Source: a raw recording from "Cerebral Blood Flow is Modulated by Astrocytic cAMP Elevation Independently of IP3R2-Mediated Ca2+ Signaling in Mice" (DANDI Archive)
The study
The authors ask whether a rise in astrocyte cAMP changes brain vessel diameter, and whether that needs calcium release through IP3R2. bPAC, a bacterial enzyme that makes cAMP under blue light, is expressed in mouse cortical astrocytes by AAV.

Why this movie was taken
It is one of many recordings of bPAC and control mice given blue-light pulses; it was not chosen for what it shows and may be uneventful. Female, 12 weeks, ketamine-xylazine anaesthesia; the file's strain field names an Itpr2 mutant line, but the caption does not, so IP3R2 genotype is unsure. Somatosensory cortex from above, one-photon macroscope. Albumin-mScarlet labels plasma, so vessels are bright; astrocytes, cAMP and calcium are not shown. Left: fluorescence. Right: smoothed change from the first 18 s, -5% (black) to +5% (white). Bright lines on both walls mean widening, dark lines narrowing, one of each movement. Clip 0 to 119.2 s, 150 frames, each averaging 4 raw frames (about 0.8 s). Blue light 18.9 to 19.9 s; its leak can dim all vessels then. Sideways shifts and broad brightness changes were corrected; even vessel brightening can be background bleaching. Scale not recorded.

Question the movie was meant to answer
Do surface vessels change in diameter or brightness after the pulse, and if so which, when and in what direction?

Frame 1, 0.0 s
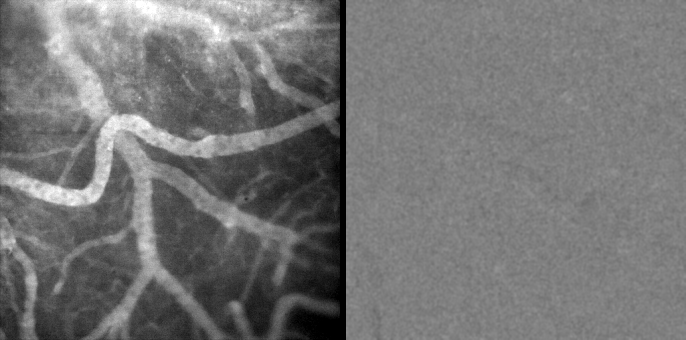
Plasma carrying albumin-mScarlet fills the pial vessels that feed and drain this patch of somatosensory cortex. The bright, winding vessel of even calibre that crosses over the others is probably an artery. The dimmer tree passing beneath it, whose branches join into one trunk, is probably a vein. Fainter, blurred vessels between them lie deeper or are finer.

Arterial smooth muscle sets the calibre here: its calcium-driven tone narrows the lumen, and relaxation widens it and lowers resistance to flow. Veins have little muscle and mostly follow passively. Astrocytes, unseen here, wrap the penetrating vessels with endfeet and form the glia limitans beneath the pial ones, so they can send the muscle dilating or constricting signals such as potassium, prostaglandins or adenosine. The blue pulse at 18.9 s should make bPAC raise astrocyte cAMP, if this animal expresses it, testing whether that alone shifts vessel tone and whether IP3R2 calcium release is needed.

For now the bed is at its anaesthetised resting tone; ketamine-xylazine itself influences that tone. The change map is nearly uniform grey, with no paired wall lines along artery or vein, so calibre sits close to its baseline average. A single frame cannot reveal spontaneous vasomotion, which the remaining pre-pulse seconds may show.

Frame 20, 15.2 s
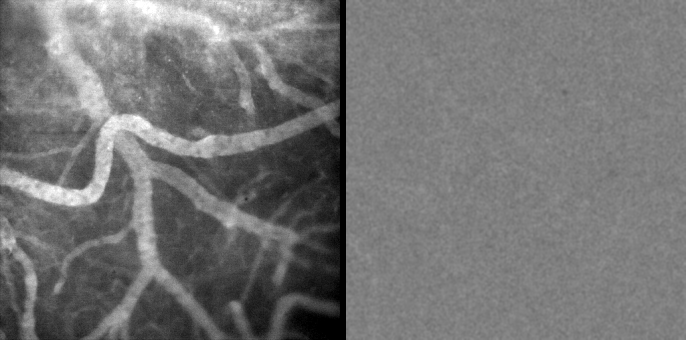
The arteries and veins hold their resting calibre through these last seconds before the pulse: the change map stays almost uniformly grey, with no lasting paired lines on the walls of either. The artery's signal dips very faintly along its course at about 12.8 s, but the dip is gone by 15.2 s, so it counts as baseline flicker rather than constriction.

Arterial muscle tone is therefore probably steady, with constriction and relaxation in balance. In awake mice, pial arteries often oscillate at around 0.1 Hz; 15 s would cover about one and a half such cycles, and none stands out here. Ketamine-xylazine may be damping that vasomotion, or the wall movements may be too small for this map to resolve.

This quiet baseline should make a sustained post-pulse change in calibre easier to recognise, though timing alone would not prove that astrocyte cAMP caused it.

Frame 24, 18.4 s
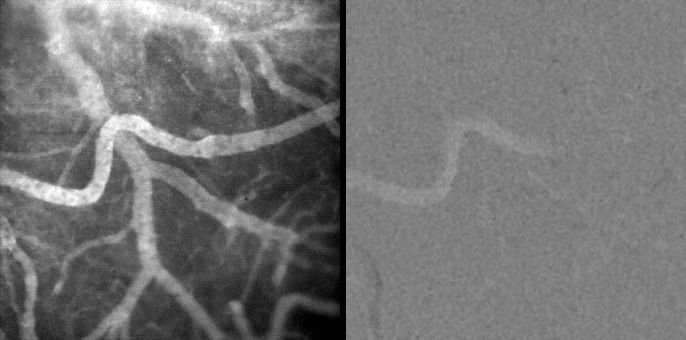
The artery's plasma signal rises just before the pulse, so astrocyte bPAC cannot have started this change. The artery brightens faintly at 17.6 s, first near the small bulge and hardly at all at the field edge; by 18.4 s the rise of about 0.5% has reached the whole curved stretch and is already weaker near the bulge. The vein beneath barely changes.

The rise fills the lumen, without clear paired wall lines, so it does not show the artery widening sideways. Its order suggests that something moves along the vessel away from the bulge, either blood with fewer red cells or a small conducted change in tone; a single weak event at this sampling cannot tell. The small vessel at the field edge, slightly bright at 12 to 14 s, now dims faintly by a similar amount, so it too fluctuates on its own.

The baseline is therefore less quiet than I said: with the opposite dip at 12.8 s, the artery's signal varies spontaneously, and later brightening of this size should not be credited to cAMP.

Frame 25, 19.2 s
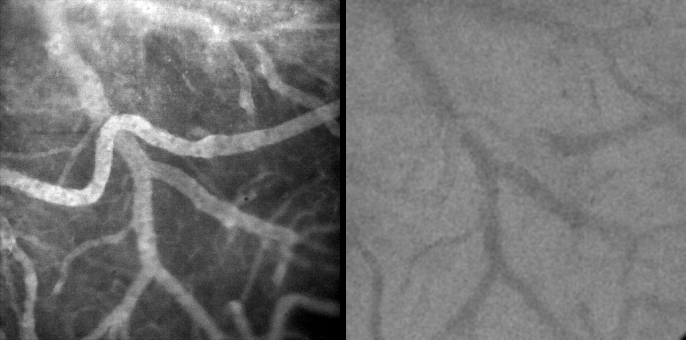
The blue light is now on, so astrocytes expressing bPAC should be starting to make cAMP, but the vessels show no calibre response yet. The venous tree, the smaller vessels and the artery beyond its bulge all dim together within one frame, evenly across their lumens and without paired dark lines on the walls. Leaked blue light, which lowers vessel contrast once broad brightness is corrected, explains this better than constriction or plasma loss: artery and vein would hardly change in step this fast.

The artery's curved stretch stays close to neutral, probably because its pre-pulse brightening persists and offsets the dimming; it need not be resisting a constriction.

bPAC responds to light quickly, but cAMP must still accumulate, act inside the astrocytes and lead to a signal that changes smooth-muscle tone, which probably takes seconds. The useful test is what remains once the light goes off.

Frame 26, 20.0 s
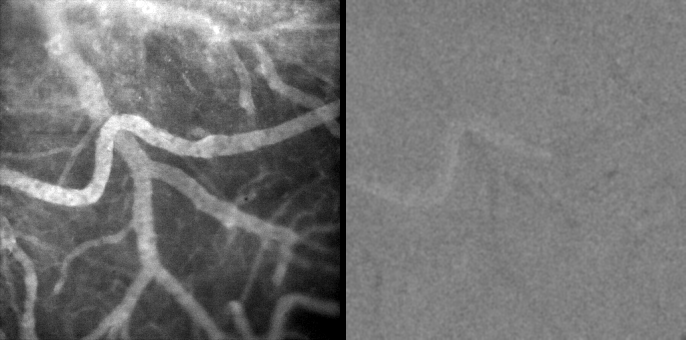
Within a single frame of the light going off, the vein, the smaller vessels and the artery beyond its bulge return almost to baseline. This supports light leak as the cause of the dimming: smooth muscle that had constricted would hardly relax this fast and in step with passive veins. Only a trace of dimming may linger in the vein.

The artery's curved stretch is again faintly brighter, evenly across its lumen and without paired wall lines, much as at 18.4 s. The pre-pulse rise has therefore probably carried on beneath the leak, and it is still not evidence of dilation or of cAMP.

This brightening stops abruptly at the bulge. A change in pressure or tone would probably spread further, so the bulge may be a junction where two streams with different red-cell content meet or leave through a diving branch; flow direction is not visible here. Astrocytes expressing bPAC should now hold raised cAMP, but the vessels show no calibre response.

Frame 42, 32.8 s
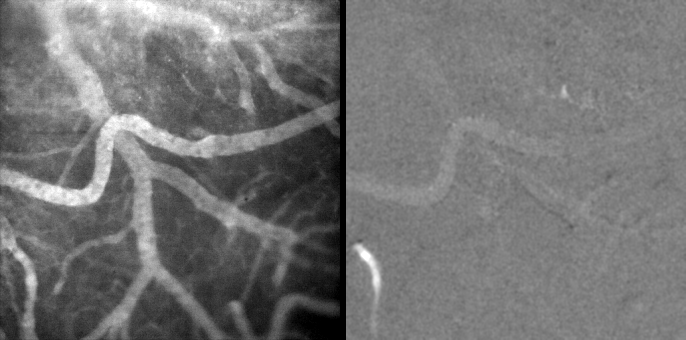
The strongest vascular change so far is in one small vessel at the field edge, where plasma signal rises without a clear change in calibre. It brightens weakly by 24.0 s, fades by 30.4 s, then jumps by more than 3% at its upper end at 32.8 s, about 14 s after the pulse, while its lower part has barely changed. A red-cell-poor stream entering from above fits this better than steady smooth-muscle relaxation, though in so narrow a vessel the two walls could merge. A second recording of this mouse overlaps this edge and shows the same vessel brightening about 14 s after its own pulse, so the event may be linked to the light rather than chance.

The artery's curved stretch falls to neutral at 22.4 to 24.0 s, then brightens from 26.4 s, near the bulge first, and stays up, so the pre-pulse rise did not simply continue. The main venous branch shows a bright and a dark wall, hinting at slight movement.

Seconds of delay would suit astrocyte signalling, but brightness in two vessels is not a shared calibre response, and cAMP was not measured.

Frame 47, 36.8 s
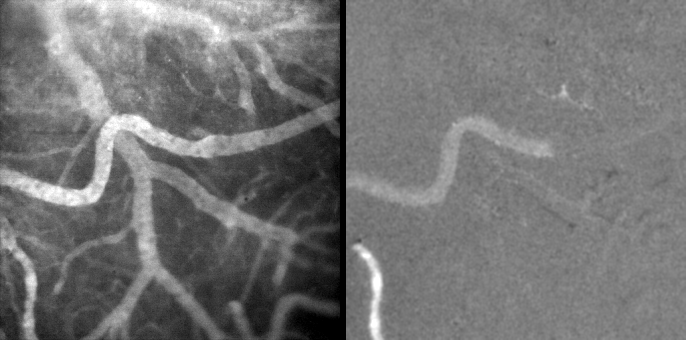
Blood with more plasma and fewer red cells has probably moved down the small edge vessel: at 32.8 s its brightening faded out partway along, but by 33.6 s it reached the field edge, and it has held since at about 3%. This advance favours a plasma-rich stream carried along the lumen, and suggests flow away from the upper end, where a dark spot abuts it. A relaxation conducted along the wall could also spread this way, but no separate wall lines support it.

The artery's curved stretch dips at 33.6 s to about 0.3%, still above baseline, then brightens from 35.2 s to its strongest level yet. Near the bulge it is brightest at 36.8 s, while the lower bend peaks one frame later, again as if the change moves away from the bulge. The rise falls away at the bulge within about one vessel width, which fits streams of differing red-cell content better than dilation, though a deeper lumen is possible. The fine branches beyond the artery also brighten faintly. The vein keeps its calibre, so a shared cAMP response remains unshown.

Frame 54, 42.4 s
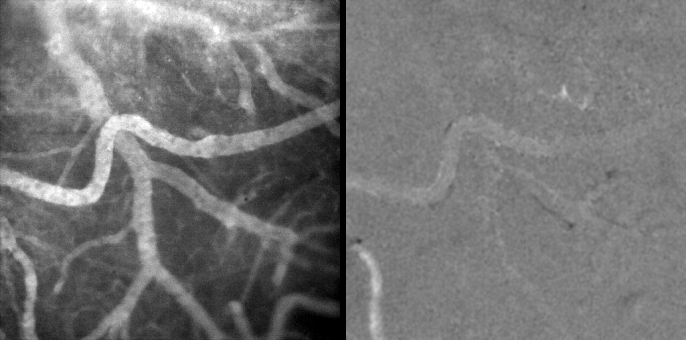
The plasma-rich blood in the small edge vessel is probably being replaced by blood of more usual red-cell content: its signal falls from about 3.5% at 36 to 37 s to about half that by 42.4 s, with a partial rebound at 39 to 41 s and no clear change in calibre. The dark spot at its upper end persists. A passing change in red-cell supply fits this better than lasting dilation, but relaxation that is now reversing remains possible in so narrow a vessel.

The artery's curved stretch falls at 38.4 s, recovers by 40.0 s and fades to its weakest of this interval by 42.4 s, yet it stays about 0.5% above baseline. Two things are therefore superimposed: swings within seconds, which suit fluctuating plasma content or vasomotion, and a slower rise present since 26.4 s, whose cause is open. Faint dark edges touch both sides of the steep limb at 42.4 s, too brief and patchy to call constriction.

The venous trunk gains a thin bright line along one wall from about 40 s, while its main branch keeps one bright and one dark wall. Together these suggest the vein is shifting slightly sideways rather than widening. No shared calibre response has appeared 22 s after the pulse.

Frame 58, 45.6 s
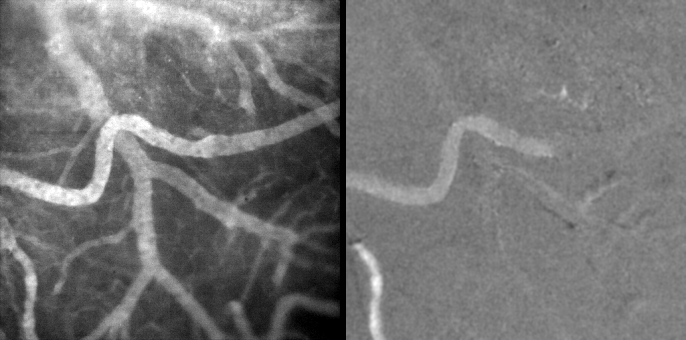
The artery's curved stretch is refilling with signal, probably as blood carrying more plasma and fewer red cells enters it: from 43.2 s it brightens steadily to 45.6 s, evenly across the lumen and without clear paired wall lines. The rise still stops at the bulge while the segment beyond returns almost to neutral, which favours separate streams over arterial relaxation, though a deeper lumen remains possible. The faint dark edges on the steep limb largely fade, so they did not mark a lasting constriction.

The small edge vessel also brightens again from 44.0 s, so the replacement by ordinary blood I described was only a temporary dip. The two vessels may share an upstream fluctuation in red-cell supply, but at 33.6 s they diverged, so this match may be chance.

The line along the venous trunk weakens, consistent with slight movement rather than widening. About 26 s after the pulse, no shared calibre response to cAMP is visible.

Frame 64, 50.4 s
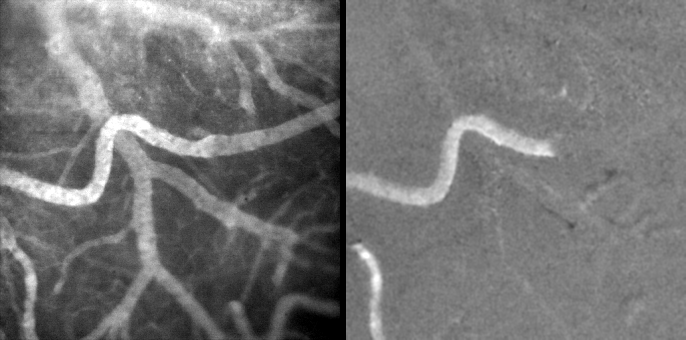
Blood with more plasma and fewer red cells is probably filling the artery's curved stretch again, now to its strongest signal so far, about 2 to 3%. The signal slips back at 46.4 to 47.2 s, recovers slowly, then climbs quickly from 49.6 to 50.4 s. The part near the bulge brightens first, as in several earlier rises, and at 50.4 s the limb toward the field edge has gained less than half as much. This order suggests that plasma-rich blood enters at the bulge and flows away from it, so the bulge is more likely an inflow site than the diving exit I suggested; a change in tone conducted along the wall would share this order.

The artery's contrast over the tissue is now about a quarter above rest, yet its width has not grown. A round vessel deep enough to add a quarter to its light path should widen too, so a deeper lumen is unlikely to explain the rise alone. The segment beyond the bulge stays near neutral, the vein keeps its calibre, and the small edge vessel stays bright. About 30 s after the pulse, a cAMP-driven dilation is not shown.

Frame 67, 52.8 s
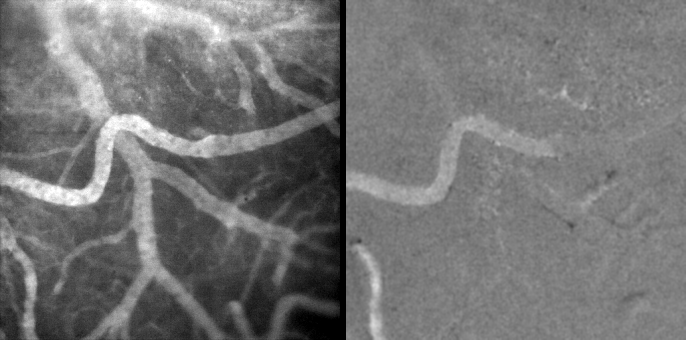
A pulse of plasma-rich blood is probably passing along the artery's curved stretch, with ordinary blood following it. The signal near the bulge already falls at 51.2 s, when the lower bend and the limb toward the field edge reach their peak; these fade from 52.0 s, and by 52.8 s the whole stretch has weakened. The end that brightened first has also faded first, one frame or about 0.8 s earlier, which strengthens the case for movement away from the bulge. A relaxation and recovery travelling along the wall could look similar, but the width does not grow with the signal.

The small edge vessel also dims, its upper end leading at 51.2 s, consistent with the flow direction suggested earlier. Beyond the bulge, the artery shows only a faint bright line, more like slight movement than dilation, and the vein keeps its calibre. About 33 s after the pulse, the quick pulse is not what a sustained cAMP effect would look like, but the signal it returns to is still about 1% above baseline, and that raised floor is unexplained.

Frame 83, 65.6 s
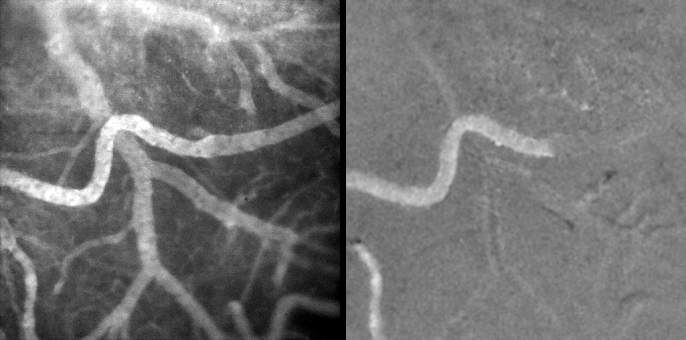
The venous trunk now gives the first hint of widening. Faint bright lines appear along both walls at 59.2 s, fade, and return more clearly by 65.6 s, about 46 s after the pulse, so the one-sided shift I inferred earlier no longer explains it fully. The apparent increase is only about 1%. With little muscle, a vein would probably be stretched passively by greater inflow or raised venous pressure. The large vein above the artery crossing shows mainly one line, so a slight focus change or movement remains possible.

The artery shows no matching step in width. Its curved stretch brightens again at 53.6 to 54.4 s, settles to a plateau a little above 1% from 56 to 64 s, and rises to about 2% by 64.8 to 65.6 s, once more earlier near the bulge, which suits another plasma-rich stream. It does not return to baseline between these bouts. Faint dark edges return on the steep limb at 61.6 to 63.2 s, then fade, so slight narrowing or movement was brief. The small edge vessel stays bright. If the venous change lasts, a delayed effect of cAMP becomes worth considering, but slow drift could produce it too.

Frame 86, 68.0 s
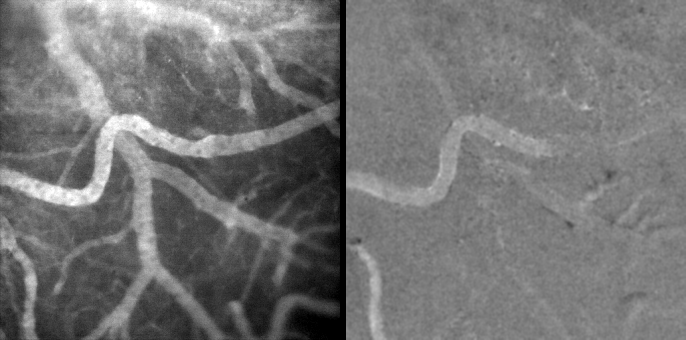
The venous trunk keeps its slight apparent widening: the two wall lines grow patchier and harder to see by 68.0 s, but along the trunk as a whole both walls remain brighter than the centre, and its width stays about 1% above baseline. Slight passive stretch is possible; so are movement or focus change, because the difference is a small fraction of the wall's blur and control recordings drift by a similar amount, though toward narrowing. The main venous branch still pairs a bright band with a dark wall, again suggesting a small shift.

Blood with more red cells is probably replacing the plasma-rich blood in the artery's curved stretch. Near the bulge the signal is already falling at 66.4 s, while the lower bend and field-edge end hold their level until then and fade at 67.2 s, the same order as the previous pulse. The small edge vessel dims too, perhaps through a shared upstream supply. Thin dark edges touch parts of both sides of the steep limb from 66.4 s, but they are too patchy to establish constriction. About 48 s after the pulse, no clear, sustained calibre response is visible.

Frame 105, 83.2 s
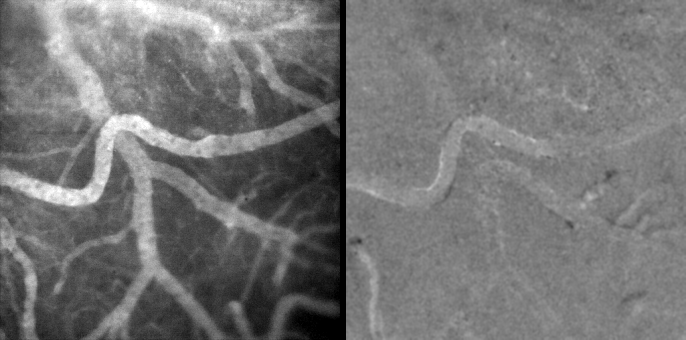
The artery's curved stretch probably carries one more plasma-rich stream, which ordinary blood then replaces: its signal dips to about 0.8% at 68.8 to 69.6 s, recovers to nearly 2% by 73.6 s, then declines unevenly to 0.7 to 1% by 82 to 84 s. The late decline is not smooth: at 82.4 s the part near the bulge is the weaker, and at 83.2 s the lower bend is, as expected if small fluctuations reach the bend about a frame after the bulge. As the lumen fades, the steep limb shows a bright line on one wall and a dark edge on the other at the bend, which suggests a small sideways shift, not dilation or constriction. Even at its weakest, the artery remains brighter than at rest.

The venous trunk's wall lines come and go, clearest at 70.4 s and at 78.4 to 80.8 s, while its width stays about 1 to 2% above baseline. Slight passive stretching is possible, but so is slow drift. The small edge vessel weakens by about a third. About 63 s after the pulse, no sustained calibre response attributable to cAMP is shown.

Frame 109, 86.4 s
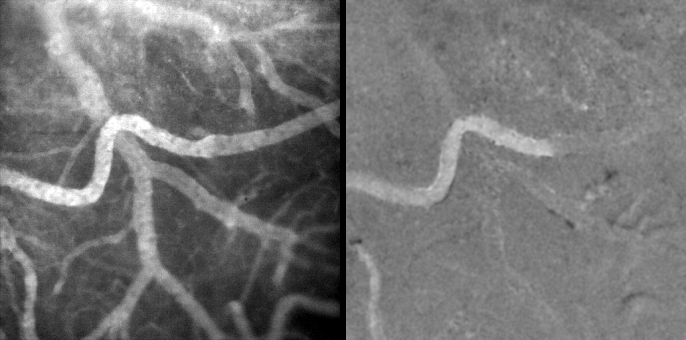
Plasma-rich blood is probably refilling the artery's curved stretch. The signal holds at 0.5 to 1% through 84.8 s, still above its resting level, begins to rise near the bulge at 85.6 s, and by 86.4 s falls off in a clear gradient from about 2.2% near the bulge to 0.8% at the field edge. The front is therefore caught partway along the vessel, which again favours entry at the bulge. The segment beyond the bulge stays nearly neutral, as expected if two streams differ in red-cell content.

The bright inner and dark outer edges at the lower bend were present before this rise and largely persist through it, so they more likely mark a small displacement than a change in calibre. The main brightenings so far recur unevenly, about 3 to 14 s apart. That overlaps the 0.05 to 0.25 Hz band of arterial vasomotion, which is itself intermittent in awake mice (PMC12361817), so rhythmic tone upstream could be gating red-cell supply; the spacing alone does not decide.

The venous trunk shows mainly one weak wall line, and the small edge vessel remains modestly bright. About 66 s after the pulse, no sustained, shared calibre response to cAMP is visible.

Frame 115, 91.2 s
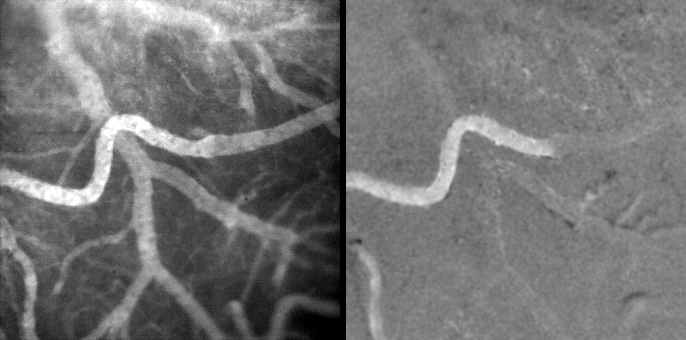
Blood with more plasma and fewer red cells probably now occupies the artery's whole curved stretch in two close pulses: the lumen peaks at 88.0 s, dips by about a quarter at 88.8 to 89.6 s and is strong again at 90.4 to 91.2 s. The field-edge end, which lagged at 86.4 and 87.2 s, peaks only at 88.8 s, when the part near the bulge has already dimmed. Rise, peak and dip thus all arrive later farther from the bulge, which supports movement in that direction.

The brightening still fills the lumen and drops at the bulge, beyond which the artery is only faintly raised. A deeper lumen from muscle relaxation remains possible, but it would have to stop at that boundary and leave the width unchanged, and the bend keeps its one bright and one dark edge, suggesting displacement rather than widening.

The small edge vessel stays modestly bright, and the venous trunk keeps mainly one wall line. About 71 s after the pulse, no shared calibre response to cAMP is visible.

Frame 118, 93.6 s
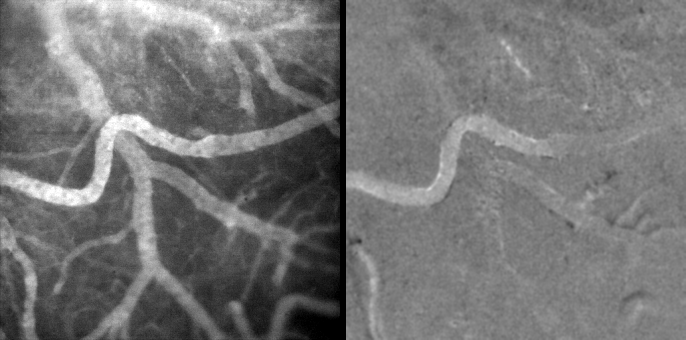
Blood with a more usual red-cell content is probably replacing the plasma-rich blood in the artery's curved stretch: near the bulge the signal falls from 90.4 s and has more than halved by 93.6 s, while the lower bend holds until 92.0 s before following. The end nearest the bulge again leads, so both the filling and the clearing suggest movement away from it. The bend keeps its bright inner and dark outer edges as the lumen dims, which again fits slight displacement rather than constriction.

A fine vessel in the tissue beyond the artery's upper bend now shows a new local change. It starts as a short bright spot near its artery-facing end, lengthens away from the artery at 92.0 and 92.8 s, and is a bright line by 93.6 s. A red-cell-poor plug probably spreads along it, perhaps because fewer cells enter or some stall upstream; a small dilation or focus change is possible, as its walls are unresolved.

The vein's calibre does not clearly change. About 74 s after the pulse, one fine vessel is too isolated to suggest a shared cAMP response.

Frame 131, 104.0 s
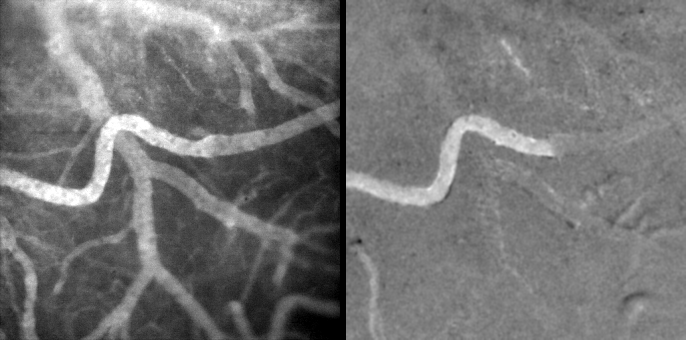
Plasma-rich, red-cell-poor blood probably returns to the artery's curved stretch in two steps. The signal is at about 1.2% at 96.0 s, peaks near 2% at 98.4 s by the bulge and at 99.2 s in the lower bend, slips back at 100.0 s, then climbs to 2.6% or more by 104.0 s. At 103.2 s the part near the bulge is again ahead of the lower bend, which catches up by 104.0 s, and the field-edge end trails both. This repeats the earlier order, though sampling remains coarse. The rise still stops at the bulge, and the bend's bright inner and dark outer edges persist at both weak and strong signal, so widening is not shown, although a deeper lumen remains possible.

The fine vessel beyond the upper bend stays bright for about 10 s after its line appeared. That suits a capillary-sized segment that few red cells now enter better than a single passing plug, though slight dilation or focus change remains possible.

The small edge vessel weakens slightly, and the vein shows only faint, broken wall lines. About 84 s after the pulse, no shared calibre response to cAMP is visible.

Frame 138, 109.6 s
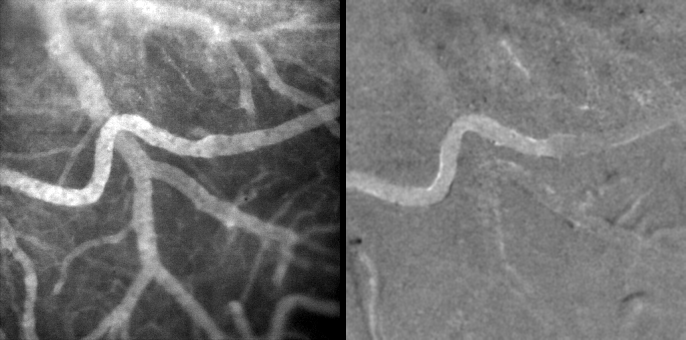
Blood with a more usual red-cell content is probably washing back into the artery's curved stretch. Its signal peaks at about 3% at 104.8 s, then declines to a plateau near 1.7% by 109.6 s. At 105.6 s the part near the bulge has already lost a third of its signal while the lower bend is unchanged and the field-edge end is still rising, which again indicates movement away from the bulge; after that the stretch fades nearly together. The level it settles at is higher than between earlier bouts.

As the lumen dims, the bend's bright inner edge stands out more while its outer edge stays dark or neutral, so a small displacement still fits better than a change in calibre. Beyond the bulge, the artery keeps one thin bright line along its course without a clear partner, more like slight movement than dilation.

The venous trunk keeps mainly one wall line, the small edge vessel weakens a little, and the fine vessel beyond the upper bend stays bright, supporting a lasting local change there. About 90 s after the pulse, no shared calibre response to cAMP is visible.

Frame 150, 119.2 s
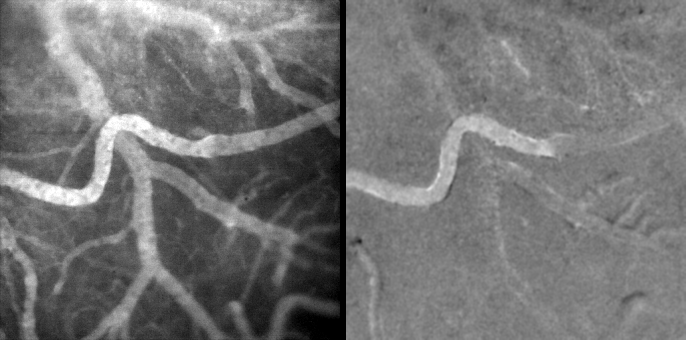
The artery's curved stretch stays plasma-rich to the end, with no further large bout: its signal holds near 2%, varying only slightly from 110 s. The field-edge end gains less, about 1.2%. The signal falls away at the bulge within about one vessel width, which argues against background bleaching alone, since that should also brighten the artery beyond it, and that segment has risen by only about 0.3%. The lower bend keeps its bright inner and dark outer edges, so displacement still explains its edges best. Apparent width is 1 to 2% above rest along most of the stretch and unchanged near the bulge, too little and too gradual to separate from slow drift, and too small for a deeper round lumen to explain a contrast gain of about a fifth.

The main venous branch changes little, while the trunk keeps mainly one wall line. The small edge vessel has faded to about a tenth of its peak, so its brightening was transient; the fine vessel beyond the upper bend stays bright.

To about 99 s after the pulse, this recording shows an arterial signal that fluctuated before the light and then settled higher, but no clear, shared calibre response. It does not establish whether cAMP rose or whether IP3R2 matters.

